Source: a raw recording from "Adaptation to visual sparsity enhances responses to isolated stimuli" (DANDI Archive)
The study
The authors image genetically targeted neurons of the motion-vision pathways in the optic lobe of living, head-fixed Drosophila by two-photon microscopy while the fly views light and dark patterns. They ask how these neurons adapt to stimulus sparsity, that is, whether contrast changes are rare and isolated or dense.

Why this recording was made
It is one of many covering several cell types, and was not chosen for what it shows. Mi1 neurons (ON-pathway medulla cells) of a 2-7-day-old female express GCaMP6f (UASGC6f; R19F01), brighter when calcium rises. Top panel: fluorescence. Bottom: difference from each pixel's median in this clip (grey none, white brighter, black dimmer), smoothed more. One optic-lobe plane; 0 to 59.69 s, starting 0.4 min into a 7 min recording; 195 frames, each averaging 4 raw frames, about 0.31 s apart at the stated 13 frames/s (the file also gives a conflicting rate of 3). Background subtracted, contrast fixed, scale not recorded; orientation may be rotated or mirrored. Stimulus types and times are not recorded. Speckle is photon noise; paired black and white edges may be tissue motion; faint stripes may be stray stimulus light. Bleaching was not corrected.

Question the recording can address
Does calcium in Mi1 neurons change during the minute, and if so where and when?

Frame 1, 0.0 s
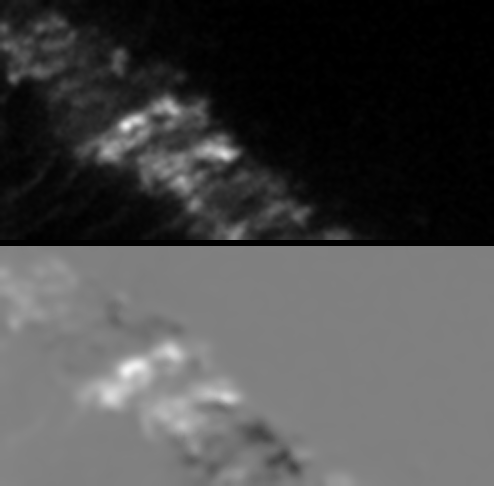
These are Mi1 neurons, one per medulla column, so each reports brightness at roughly one point in the fly's visual field. In earlier work, light hyperpolarizes photoreceptor-driven L1 cells, which release less glutamate; Mi1, freed from that inhibition, depolarizes, admits calcium and excites T4 motion detectors through acetylcholine. L1 is not the whole story: Mi1 still answers light when only its own glutamate-gated chloride channel GluClα is removed, and GABA inputs help shape the response [PMC6845231]. Its arbors mainly occupy medulla layers M1, M5 and M9-10. The experiment asks how such contrast responses adjust when changes are rare or dense; here, GCaMP6f reports calcium in each arbor.

The diagonal band is probably medulla neuropil cut so that neighbouring columns lie along its length, with arbors and neurites crossing it; faint fibres beside it may be Mi1 neurites. I cannot assign layers from this plane.

Calcium is already uneven. Mi1 processes in a strip crossing the middle of the band are about 70% above their own clip median, and a neighbouring strip about 40%, so their brightness is not just high expression or dense arbor. On one side, the columns next to the middle strip are dim, slightly below median, while the far end beyond them is mildly above it. The opposite end tapers to a tip and is clearly below median there. Neighbouring columns probably see different local contrasts, though tissue displacement could contribute to the adjoining light and dark edges, and bleaching could favour early brightness. One frame cannot show whether calcium is rising or falling.

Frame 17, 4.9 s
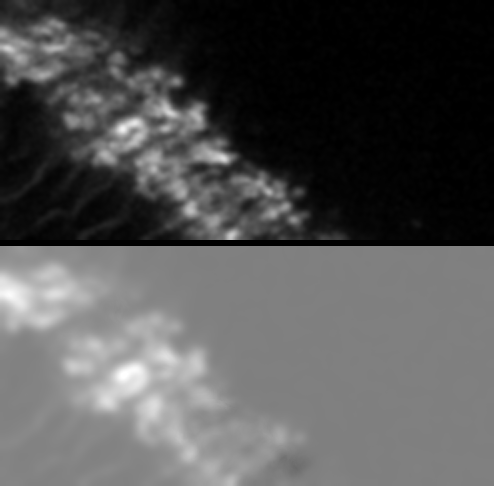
Mi1 neurons shift from activity in a few columns to elevated calcium across nearly the whole sampled row. For the first 3.4 s the middle strip stays bright, while its neighbour weakens. GCaMP6f usually decays within a fraction of a second to about a second, and a step of light leaves Mi1 calcium on a plateau [PMC6845231], so the middle strip probably receives sustained or repeated ON drive rather than showing the tail of one earlier response.

At 4.0 s arbors at the far end, beyond the dim columns, brighten in a single step to about twice their clip median, and they hold that level for three frames without spreading. At 4.9 s they rise again, and now the dim columns, the middle strip and the outer edge beside it rise too, while the opposite end gains less and its tip stays below median. The step at 4.0 s therefore looks like a local light increment at the far end's visual position; the rise at 4.9 s looks like a separate increment reaching many positions, the far half first, through relief of L1 inhibition. A moving edge and independently changing patches would still look alike.

Bleaching cannot produce a rise. The fibres beside the neuropil also brighten, consistent with calcium in Mi1 neurites, although a small focus shift could contribute.

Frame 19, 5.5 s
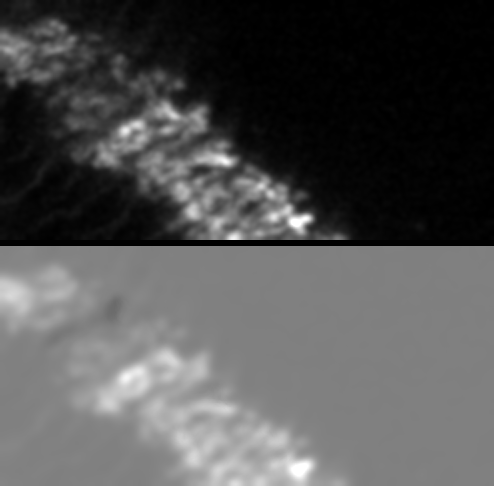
Mi1 activity shifts along the row: the end that lagged at 4.9 s now responds, while the columns recruited earlier lose calcium. Within about 0.3 s, arbors at the lagging end rise to the highest level above median in the plane. They fall partway back over the next 0.3 s, except for a small patch at the outer tip, which was below median at 4.9 s and is now the brightest. The formerly dim columns return to near median, with small spots below it, and the far end beyond them fades. The middle strip stays high.

The order (far end, dim columns, then opposite end) fits a brightness change sweeping across visual space better than one full-field flash, though separate patches switching in turn could match. The quick partial fall suggests a brief ON drive that weakened, as L1 inhibition returned or Mi1 adapted. The features at the lagging end smear briefly during the peak, so movement may add to the change, but opposite signs along the row argue against a uniform brightness artefact.

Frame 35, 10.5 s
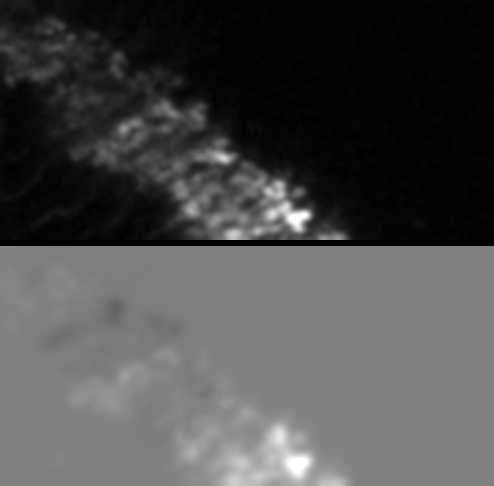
Mi1 calcium falls across most of the row, while a few columns hold or change their calcium on their own schedules. By 6.5 s the end that peaked last is near median except at its outer tip. The far end, however, stays about 50% above its clip median until 8.3 s. The middle strip falls to about half its earlier excess by 6.5 s and holds a weak plateau of about 30% until 10.2 s. In earlier work Mi1 calcium answers a light step with a transient that settles to a plateau within about 2 s [PMC6845231], so lasting local ON drive at these two sites fits, with fading drive or adaptation as the plateau sinks.

The tip rebounds mildly around 7.1 s and is below median again by 9.5 s. At that moment a narrow column among the formerly dim ones, with a cluster at the outer edge and a fainter partner deeper in, is above median. A second later these reverse: the column falls back and the tip jumps to more than twice its median, with the rest of the opposite end starting to rise beside it. GCaMP6f turnover is fast enough for this exchange, so each site probably follows contrast at its own visual position. Local changes of this kind can coexist with a sweep. Bleaching alone would not spare the tip.

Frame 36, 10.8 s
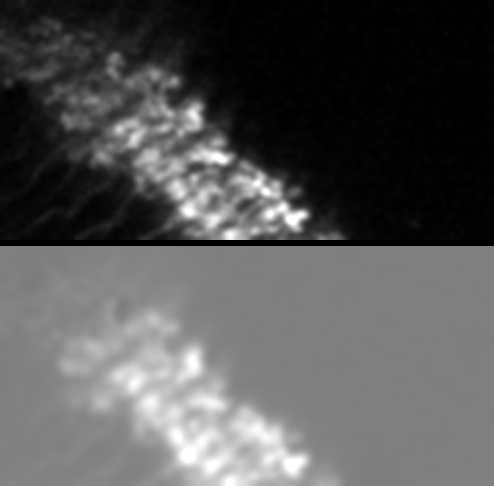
Mi1 neurons pass a rise in calcium along the row from the tip toward the far end, the reverse of the order at 4.9-5.5 s. The tip was already strongly active at 10.5 s and the rest of the opposite end was beginning to rise. Within the next 0.3 s arbors from the opposite end through the middle strip go to more than twice their median, the deeper arbors of the formerly dim columns gain about half as much, and the far end remains near median. A light increment probably reached neighbouring visual positions in quick succession, relieving L1 inhibition in one column after another. That fits a bright edge moving the opposite way to the earlier one; patches brightening in sequence would look alike.

The middle strip's strong return shows that its fading was reversible, not bleaching; weakened ON drive or short-lived adaptation still fits. Neurites beside the neuropil brighten too, as at 4.9 s. Arbors shift slightly, but displacement alone would not produce such a broad gain without matching losses; a focus change could add to it.

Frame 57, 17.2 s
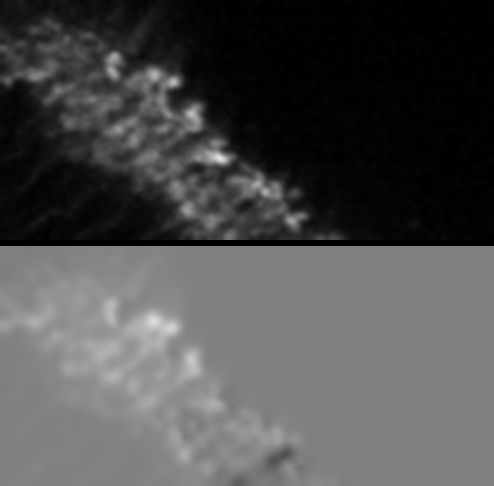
Mi1 neurons complete the tip-to-far-end passage, drop quickly, and then calcium rises again with the balance along the row reversed. At 11.1 s the far end peaks at more than twice its median while the opposite end has already lost half its excess. By 11.7 s most arbors are near median; this fits a brief ON drive followed by GCaMP6f decay, with returning L1 inhibition or Mi1 adaptation as possible causes. From 12.9 to 16.0 s the opposite end is mostly below median, while the far end rises mildly by 14.2 s and a spot on the outer edge beside the middle strip strengthens around 15 s.

The outer-edge cluster of the formerly dim columns flickers up at 16.0 s. By 17.2 s a broader rise runs from the far end through those columns to the middle strip, getting weaker toward the opposite end, where the tip is still below median. The columns that responded most at 10.8 s are therefore not simply the most excitable; the light increment has probably reached the far end's visual positions first this time, although lingering adaptation at the opposite end could add to the difference. Recovery also argues against bleaching.

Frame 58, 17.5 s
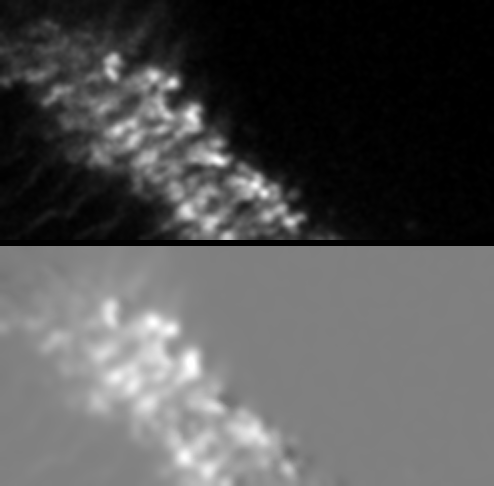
Mi1 activity moves along the row: within 0.3 s, arbors from the formerly dim columns through the middle strip to the opposite end gain calcium strongly, while the far end fades toward median. The opposite end reaches nearly twice its median, having been close to it at 17.2 s and below it before that. Its dark patch largely fills in, but the tip is only slightly above median and small dark spots remain at the outer edge.

Such a fast recovery makes lasting adaptation an unlikely reason for that end's weak response at 17.2 s; its columns probably had not yet received the light increment that relieves L1 inhibition. The order, far end and formerly dim columns first, then the opposite end, repeats that at 4.9-5.5 s and reverses that at 10.5-11.1 s. This supports a brightness edge crossing visual space, though patches switching in sequence remain possible. The far end's simultaneous loss argues against a uniform brightness artefact, but a slight tilt or focus shift could contribute to its fading.

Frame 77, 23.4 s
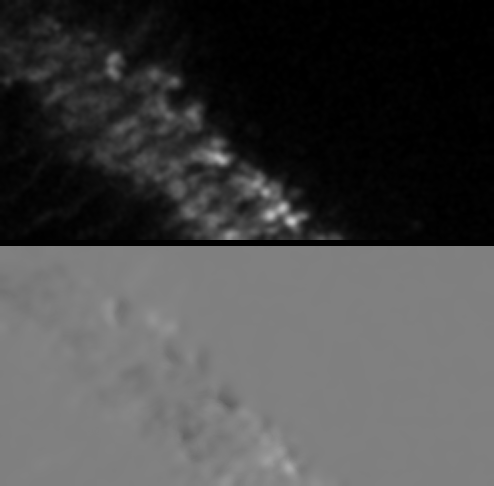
Mi1 neurons at the tip are recruited last, then the row loses calcium in the order it gained it and settles with only small local responses. At 17.8 s the opposite end and tip rise to more than twice their median while the far end is already below it. By 18.5 s the formerly dim columns are near median and the tip is brightest; by 19.4 s most of that end is at or below median, and the far end is more than 40% below. Matched recruitment and decay order favours a bright feature crossing visual space in about 0.7 s, though patches switching off in turn could look alike.

The opposite end stays low until about 23.1 s, longer than GCaMP6f decay needs, so ON drive was probably absent there, with renewed L1 inhibition. Meanwhile the outer-edge spot beside the middle strip, with a faint streak running inward from it, is above median until about 22 s and strongest near 20.8 s, and the outer-edge cluster of the formerly dim columns takes over, peaking at 22.2 s. Each is perhaps one column or a few under local drive; dark flanks leave tissue displacement possible.

By 23.4 s that spot has faded and the tip region starts to rise, so bleaching cannot explain the decline.

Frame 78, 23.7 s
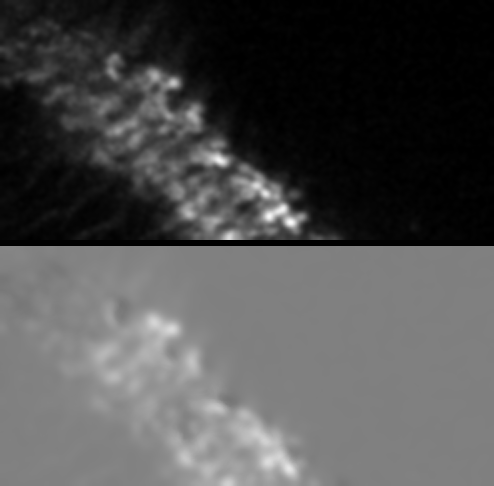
Mi1 neurons across most of the sampled row raise calcium again, and again the tip leads. The tip region alone was rising at 23.4 s. Within the next 0.3 s the opposite end, the middle strip and the outer-edge cluster of the formerly dim columns go well above median, the other arbors of those columns gain only about a third of their median, and the far end does not respond. The arbors between the middle strip and the opposite end gain less than either.

This is the order seen at 10.5-11.1 s, about 13 s earlier, and the reverse of that at 4.9-5.5 s and 17.2-17.8 s. A light increment probably crossed neighbouring visual positions from the tip's side within a few tenths of a second, relieving L1 inhibition in those columns; separate patches remain possible. The opposite end gains about 65% of its median, less than half of what it gained at 10.8 s, so this light increment was probably weaker, briefer or less well placed for those columns, or Mi1 gain was lower. The arbors look sharper than at 10.8 s, so steadier tissue may add a little, but the unchanged far end argues against focus explaining it all.

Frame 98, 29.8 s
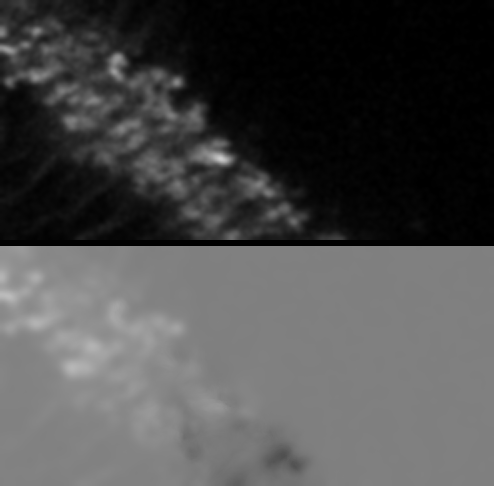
Mi1 neurons carry the tip-led response to the far half and lose it, then single columns appear to take over in turn before the far half is recruited again. At 24.0 s the formerly dim columns peak at more than twice their median and the far end joins, while the opposite end has already lost most of its excess; by 24.3 s that end is below median. A narrow strip crossing the band's depth at the edge of the formerly dim columns stays high through 24.6 s, then weakens over about 2 s. Its full-depth shape fits one or two Mi1 columns whose arbors share one visual input across layers.

At 26.5-26.8 s the tip brightens while its neighbours stay low. By 27.7 s it has fallen below median and a neighbouring strip toward the middle rises, strongest at 28.0 s and still elevated at 29.2 s. Local ON drive probably shifted between adjacent visual positions, by motion or separate flicker.

By 29.8 s that strip has faded and calcium rises steeply from the far end through the formerly dim columns, with the tip below median. This far-end lead recalls 4.9 and 17.2 s; opposite changes along the row argue against focus alone.

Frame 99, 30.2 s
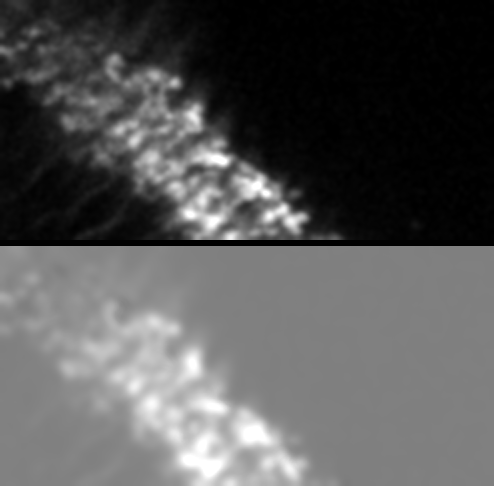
Mi1 activity shifts along the row from the far end for a third time: within 0.3 s, arbors from the middle strip to the tip rise far above median, while the far end fades toward it. The tip, which was about 40% below median at 29.8 s, is now almost twice its median. Both outer and inner parts of the opposite end brighten together, as expected if each Mi1 neuron carries one visual signal through its layered arbors.

This matches the order at 4.9-5.5 and 17.2-17.8 s, about 12-13 s apart on the stated clock, and the tip-led responses at 10.5-11.1 and 23.4-24.3 s are spaced similarly and fall midway between. Mi1 is therefore probably following a repeating light pattern, about one increment every 6 s with alternating order, rather than firing spontaneously. A bright edge crossing visual space in alternate directions now looks more likely than independent patches, though patches programmed in sequence would also repeat. The far end's simultaneous loss argues against a general gain artefact; a focus tilt could contribute.

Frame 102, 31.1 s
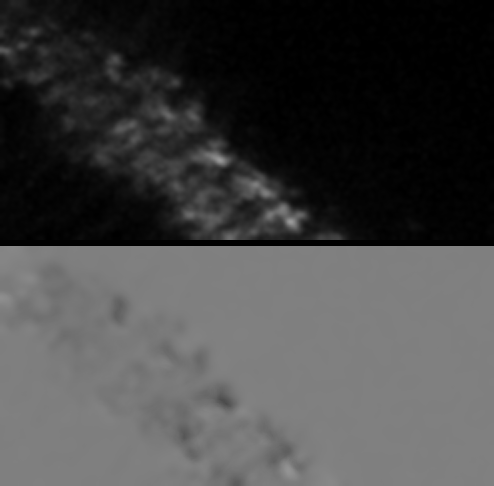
Mi1 neurons clear most of the shared calcium rise within about 0.9 s, and the decline travels along the row in the order of recruitment. By 30.5 s arbors from the formerly dim columns through the middle strip have already lost most of their excess, while the opposite end is still well above median and its tip has grown brighter still. The opposite end nears median next, and by 31.1 s nearly the whole row, far end included, is slightly below median, with only a small spot at the tip above it.

The tip's late peak repeats 5.5 s and supports a bright feature crossing visual space, though sequential patches still fit. A fall this fast is close to GCaMP6f's own decay, so ON drive to each column was probably brief, ended by renewed L1 inhibition or by Mi1's own transient adaptation. The neurites beside the neuropil dim too. The dark spot at the outer edge beside the middle strip falls below median along with its neighbours, so it probably reflects low calcium, with slight tissue displacement sharpening its border.

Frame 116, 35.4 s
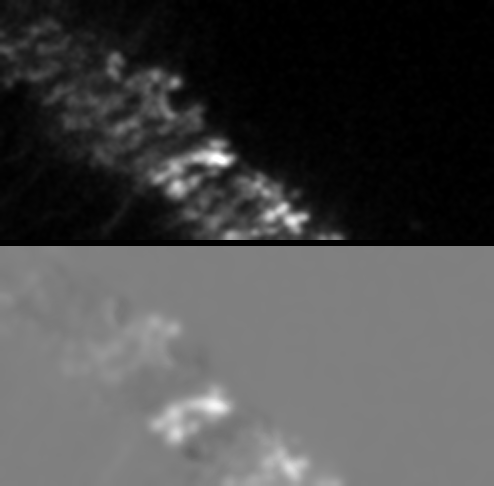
A few Mi1 columns switch on strongly while most of the row stays quiet. At 31.7 s nearly all arbors are at or below median; by 32.6 s the tip leads, the far end rises faintly and the columns between stay low. By 33.2 s a narrow strip crosses the band's full depth between the middle and the tip, about 75% above its clip median, with a smaller site beside it. The strip stays bright through 35.4 s, well beyond GCaMP6f decay, so one or a few Mi1 neurons probably receive sustained or repeated ON drive while their neighbours remain under L1 inhibition. The strip's outer end was dark at 31.1-31.7 s, so these cells moved from low to high calcium within about 2 s.

A thin fibre leaving the strip's inner end brightens with it, probably a neurite of the active cell. The outer-edge cluster of the formerly dim columns rises from 34.5 s and peaks at 35.1 s, just as the tip falls to median. At 35.4 s the tip jumps up again while the cluster weakens, so sites still vary independently.

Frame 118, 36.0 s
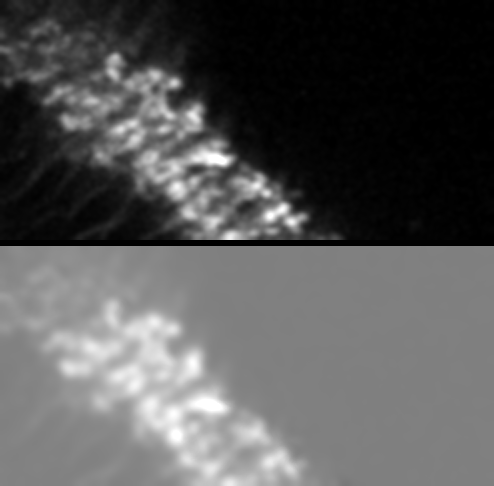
Mi1 activity travels along the row from the tip toward the far end. By 35.7 s arbors between the tip and the already active strip rise far above median, while the formerly dim columns gain little outside their outer-edge cluster and the far end sits slightly below. Within another 0.3 s those dim columns are strongly recruited and the far end rises mildly, as the opposite end loses part of its excess and the tip's outermost spot drops to about a third of its earlier excess. Neurites beside the later columns also become clearer, arguing against displacement of the neuropil alone.

This comes about 12 s after the tip-led response at 23.4-24.3 s, itself about 13 s after that at 10.5-11.1 s, and about 6 s after the opposite-order response at 30.2 s. It strengthens the reading of a bright edge crossing visual space in alternate directions roughly every 6 s, relieving L1 inhibition column by column, though programmed patches remain possible. Here the opposite end gains far more than at 23.7 s, so successive tip-led increments do not drive the same columns equally. The strip stays bright throughout, probably its own sustained drive plus the sweep.

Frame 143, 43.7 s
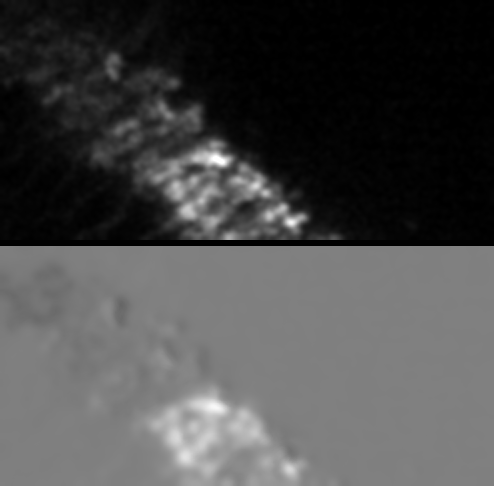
Mi1 neurons show two time courses here: a brief shared response that recurs along the row, and a long-lasting one confined to a few columns. By 37.2 s the reverse-direction response has cleared from most arbors, leaving the far end and formerly dim columns some 40% below median, but the strip between the middle and the tip stays bright. It weakens around 40.0 s without returning to median, so those Mi1 cells have been high in every frame since 33.2 s, probably under sustained local ON drive; the columns toward the tip also stay mildly high. At 38.5 s the columns beside the strip toward the far end are slightly below median while the outer-edge cluster of the formerly dim columns is up, so neighbours still vary independently.

From 42.2 s nearly the whole row is recruited again, with neurites, and the order is resolved. The far end and formerly dim columns rise first, the formerly dim columns peak at 42.5 s while the tip has barely gained, and the opposite end and tip peak at 42.8 s as the far end falls below median. This far-to-tip passage comes about 12 s after 30.2 s, as a repeating stimulus predicts. By 43.7 s the far half is at or below median while the opposite end stays high. That end outlasts the fast clearance at 31.1 s, so lingering local drive, or a slower loss of calcium, probably adds to the sweep.

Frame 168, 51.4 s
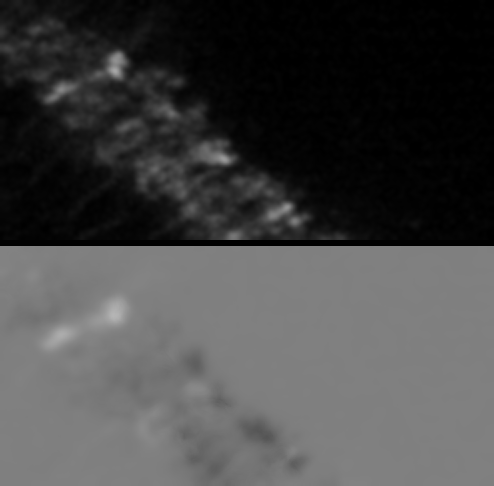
Mi1 neurons are swept once more from the tip toward the far end, between two slower local changes. From 43.7 to 47.4 s the opposite end's excess shrinks from the tip toward the middle; the strip of columns active since 33.2 s stays high longest. This is far slower than GCaMP6f decay, so ON drive probably persisted there and then weakened or was withdrawn in turn, or Mi1 adapted slowly. From 44.3 s calcium also rises at an outer and an inner swelling in the far half, joined by a thin process and probably one Mi1 neuron's layered arbors; the pair peaks at 44.9 s and fades by 47.7 s.

At 48.0 s the tip half and the paired swellings rise together. The formerly dim columns and middle strip peak at 48.3 s, and the far end at 48.6 s, when the opposite end is already back to median. This comes about 12 s after the tip-led response at 36.0 s and 6 s after the far-led one at 42.5 s, as the alternating sweep predicts. The tip half gains only about 55% of its median, as at 23.7 s and well below 36.0 s, so the light increment again favoured the far half.

By 49.5-50.2 s the opposite end is more than 40% below median. The paired swellings light up again on their own at 50.8 s and remain bright at 51.4 s, which argues against bleaching.

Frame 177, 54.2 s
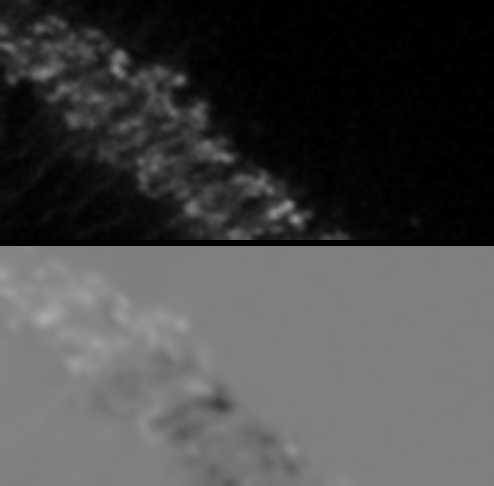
Mi1 neurons hand activity from one narrow column to a broad group in the far half of the row. The paired swellings joined by a thin process are still bright at 51.7 s and fall to near median by 52.3 s. They flicker up weakly again at 52.6-53.2 s, so this cell's ON drive probably weakened or became intermittent rather than ending once.

As the pair fades, the far end and the columns at its inner edge vary weakly; a patch there is strong at 53.5 s but falls again at 53.8 s. At 54.2 s the far end rises to nearly half above median and the formerly dim columns and their outer-edge cluster join, while the opposite end stays mostly below median, as if no light increment has reached it yet.

This far-end lead comes about 12 s after the shared response at 42.2-42.8 s and about 6 s after the tip-led one at 48.0-48.6 s, matching the order at 17.2 and 29.8 s. It is therefore probably the start of another sweep toward the tip, though locally flickering patches could look the same. The patch at 53.5 s came and went before it, so it probably reflects separate local drive. Late, local recruitment also argues against bleaching or a uniform gain artefact.

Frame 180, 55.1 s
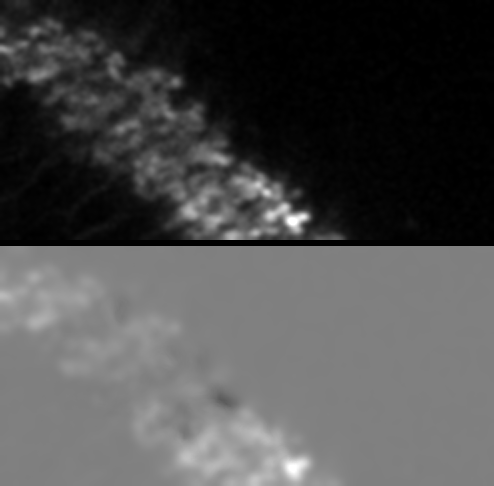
Mi1 neurons carry the predicted wave of calcium along the row to the tip in about half a second. At 54.5 s arbors from the formerly dim columns through the middle strip are strongly active and the opposite end is joining, but the tip is at or below median. By 54.8 s the opposite end and tip have risen to about two and a half times their median while the formerly dim columns have lost much of their excess, and by 55.1 s the response is waning everywhere except the far end, with the tip still highest.

Onset and decay thus share one order, about 12 s after the response at 42.5 s. This supports a repeating bright edge that briefly relieves L1 inhibition in column after column, although patches programmed in sequence would look alike. In form the wave most resembles the far-led ones at 4.9-5.5 and 29.8-30.5 s, which also recruited the far end more strongly than those at 17.2 and 42.2 s, so the light pattern may repeat fully only about every 25 s. Neurites brighten with the wave's first half, then dim.

The far end stays above median at 55.1 s, after the wave has passed, so its Mi1 cells probably receive separate weak drive of their own.

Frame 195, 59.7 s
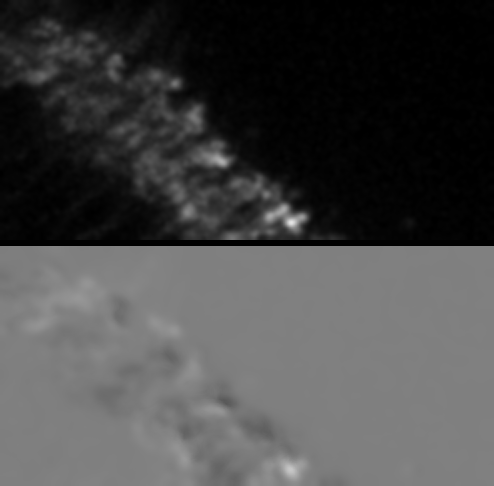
Mi1 neurons clear the wave, then calcium stays high mainly at the two ends of the row. By 56.0 s columns from the middle strip to those bordering the opposite end are about 40% below median, as expected once ON drive ends and L1 inhibition returns. At 56.3-56.6 s the opposite end and tip brighten again while those columns stay low. The tip had not dropped below median first, and striping at 56.0 s blurs the trough, so this is a second rise rather than a clear dip and rebound. Rises of the tip also came about 2 s after the far-led waves of 5.2 and 30.2 s, but not after those of 17.5 and 42.5 s, so it may belong to a longer, roughly 25 s stimulus cycle.

The opposite end returns to median by 57.8 s while the tip fades more slowly, the middle drifts back toward median, and by 59.7 s the tip and the outer-edge cluster of the formerly dim columns are above it, the far end only marginally. The tip probably gets continued local drive; the next tip-led sweep is due at about 60-61 s, so the clip ends too soon to test it.

Over the minute, then, Mi1 calcium does change: brief recurring waves overlie slower activity in a few columns. Without stimulus times, their cause stays inferred.

